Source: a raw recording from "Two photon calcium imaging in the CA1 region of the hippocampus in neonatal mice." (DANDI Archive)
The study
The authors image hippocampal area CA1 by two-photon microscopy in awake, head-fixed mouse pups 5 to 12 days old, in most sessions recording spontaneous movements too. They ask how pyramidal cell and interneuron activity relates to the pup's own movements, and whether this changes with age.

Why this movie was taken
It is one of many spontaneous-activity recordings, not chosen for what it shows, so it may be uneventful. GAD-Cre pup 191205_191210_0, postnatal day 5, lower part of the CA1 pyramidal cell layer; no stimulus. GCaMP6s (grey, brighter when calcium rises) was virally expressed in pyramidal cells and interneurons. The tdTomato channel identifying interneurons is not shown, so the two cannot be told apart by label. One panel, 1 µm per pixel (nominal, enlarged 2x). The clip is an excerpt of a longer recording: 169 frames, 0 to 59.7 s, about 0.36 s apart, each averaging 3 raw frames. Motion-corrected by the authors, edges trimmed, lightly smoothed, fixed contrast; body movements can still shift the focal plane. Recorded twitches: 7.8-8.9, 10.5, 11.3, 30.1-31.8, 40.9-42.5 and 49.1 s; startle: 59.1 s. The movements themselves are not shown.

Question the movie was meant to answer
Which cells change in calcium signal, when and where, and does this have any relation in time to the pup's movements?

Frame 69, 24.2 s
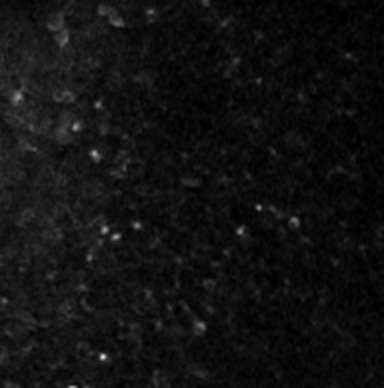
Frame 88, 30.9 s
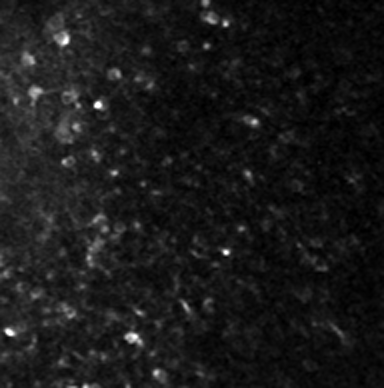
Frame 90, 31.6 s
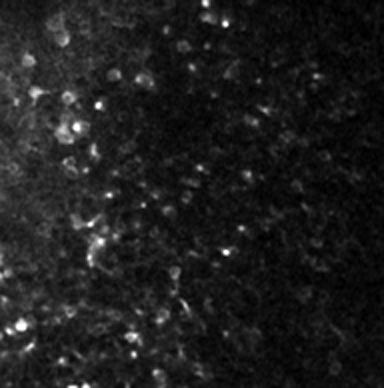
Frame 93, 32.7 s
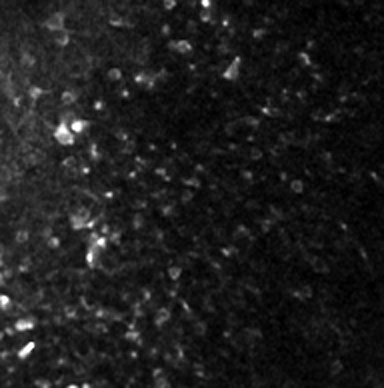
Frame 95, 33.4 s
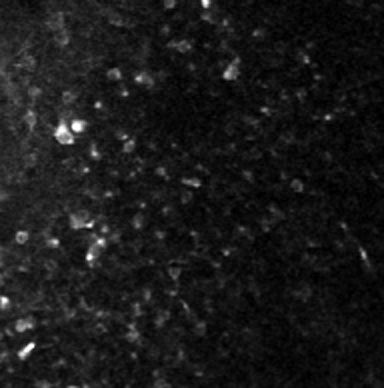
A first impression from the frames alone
The same small off-burst ensemble appears twice, about 38 s apart. Seen: at 18.5-20.3 s the two adjacent rings, a faint inverted-V process and the edge soma pair are visible together, in a period with no listed movement. At 57.9-59.7 s profiles at the same places return: one ring, the V process and the edge soma first, then the second ring. In the sheets the edge soma pair and the V process are not evident in any large burst. The slender process with its spot is also visible in both windows, though not only there. Inference: this may be a recurring local assembly, separate from the twitch-related population. Shared local input, clonal or electrical coupling, or two returns to the same focal depth could each explain it. The elongated soma is visible in both windows, which weakens a large focal shift but does not exclude a small one. The notes treat the two windows as unrelated loose groups.

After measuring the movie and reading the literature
Same few cells fire together twice between bursts
In a five-day-old mouse's hippocampus, 8 of about 13 spots that lit up in one quiet moment lit up again in another 39 seconds later, where about 1 was expected by chance; whether they form a real circuit is untested, and similar repeating groups are already known at this age.

The test that would settle this, axial position from the tdTomato channel, cannot be run on this movie, and one stand-in for it came out against my reading. With that said, the repeat itself is real in the pixels.

Between its large, twitch-associated bursts, CA1 in this five-day-old pup is sparse. Two neighbouring ring-shaped somata, a pair of somata near the left edge and a small neighbour rise around 18.3-19.7 s and again around 57.6-58.6 s. A detector found 13 sites starting in the first window and 25 in the second; 8 are the same, against about 1.1 expected when onsets are shuffled with bursts and quiet periods kept apart. Those windows were picked by eye, but a scan of every off-burst window pair also put this one first, family-wise p 0.017, and 0.005 after merging duplicates. Dropping processes and spots leaves 4 soma sites against 0.87 expected, p 0.008.

The group is looser than first described. Six of 8 members also fire at other times, and the other two are decaying when the clip opens, after a field-wide burst. Five lie in the lower-left, more than chance, yet members are no closer together than other sites active in these windows. The V-shaped process is convincing only the second time, the slender process fires often, and firing order is not kept.

A return to the same depth could also bring the same profiles back. Lateral shift is negligible. Background texture is ordinary away from the group, but in the lower-left the two windows matched at the 98th percentile. Removing bleed from bright cells brought this to about the 77th, not to nothing, and the measure is weak. Members rise one after another and decay slowly, which favours calcium. I put the focus rival at 0.2.

Neither episode follows a listed movement closely. In 1 of 5 other movies, a sibling pup, 9 scattered sites repeat, 1.8 expected; the others, including this pup's upper layer, do not pass. Averaging and smoothing cannot create two returns, but a one-minute excerpt cannot say how often they occur.

Cause is untested. The passages I read of the source paper do not describe this. Repeating motifs in CA1 at P3-4 are published (PMC9762703). What is left is their off-burst timing in an awake pup, resting on two returns here and one sibling movie.

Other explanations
1) Return to the same focal depth (about 0.2). The needed test, axial position from the tdTomato channel, cannot be run here. Stand-in, background texture: outside the ensemble region r 0.79, ordinary for quiet blocks. In the lower-left with sites masked it came out FOR this rival: r 0.85, 98th and 97th percentile of all other blocks. Stricter masks gave the 85th-94th percentile of quiet pairs, and masking bright cells too, by rank correlation, 67th-77th (lag-matched 68th-84th). So bleed from bright cells may explain part of it. In a check the second window still matches 19-22 s best, but the first matches 36-40 s and 4 s as well or better, when the set was silent. The texture measure is also weak: blurring by 0.7-1.5 px barely lowered r (0.85 to 0.83). Also against: xy shift at most 0.3 px, none above 0.9; staggered rises, slow decays.
2) Chance after picking a pair by eye (about 0.15). Against: family-wise p between about 0 and 0.03 over settings. For: two events, slow indicator.
3) Cells generally active in quiet periods. Against: shuffles kept off-burst onsets off-burst; few other quiet windows share members (19.2 vs 51.4 s shares 3). 
4) Some members are processes of the same neurons. (369,148) and (220,277) look like processes. Two rings, two edge cells and a neighbour remain as separate somata.
5) Movement. 18.5 s is about 7 s after the last listed twitch, 57.9 s about 9 s after one. Unscored movements cannot be excluded.
6) Clonal or electrical coupling: untested.
7) Processing: 3-frame averaging and smoothing blur timing and can merge neighbours but cannot create two returns 39 s apart. Excerpting can mislead: 60 s of 12,500 raw frames cannot show how often the set fires overall.

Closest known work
PMC9762703 (opened in part): two-photon CA1 imaging in mice at P3-4, P10-12, P17-19. Finds significant repeating activation patterns ('motifs'), 5.9 per field at P4, each holding 17.8% of patterns; weak distance dependence of pair correlations. Same: repeated partial co-activation in neonatal CA1, without clear clustering. Differs: nitrous oxide for these data; the passages read do not separate off-burst motifs or relate them to twitches. Left as new: only the off-burst timing away from listed movements in an awake P5 pup.
PMC9363116 (opened in part): same data; SCEs and movement locking; no repeated off-burst subset in the passages read.
PMC7486410 (abstract only): early-born GABA hub cells orchestrate neonatal synchrony.
PMC12695024 (abstract only): tracks neurons across days in barrel cortex pups; other area and timescale.
PMC11489827 (abstract only): silencing of synchrony in neonatal CA1.

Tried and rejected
Local assembly: distance test p 0.65. Fixed firing order: rho 0.40, p 0.32. Third return at t = 0: 2 of 8 members. Focal return: texture tests mixed; the first (r 0.77) included the ensemble region. ROI-free onset-image correlation: rank 11 of 2415, lower-left rank 9. Sibling's top pair (1.0 vs 29.0 s) was inflated by duplicate sites and only 3 remain after merging; the 16.4 vs 48.6 s pair survives. At the laxest threshold another main-movie pair (1.0 vs 20.6 s, 3 shared) ranked first, and at one setting 19.2 vs 51.4 s (3 shared) did.

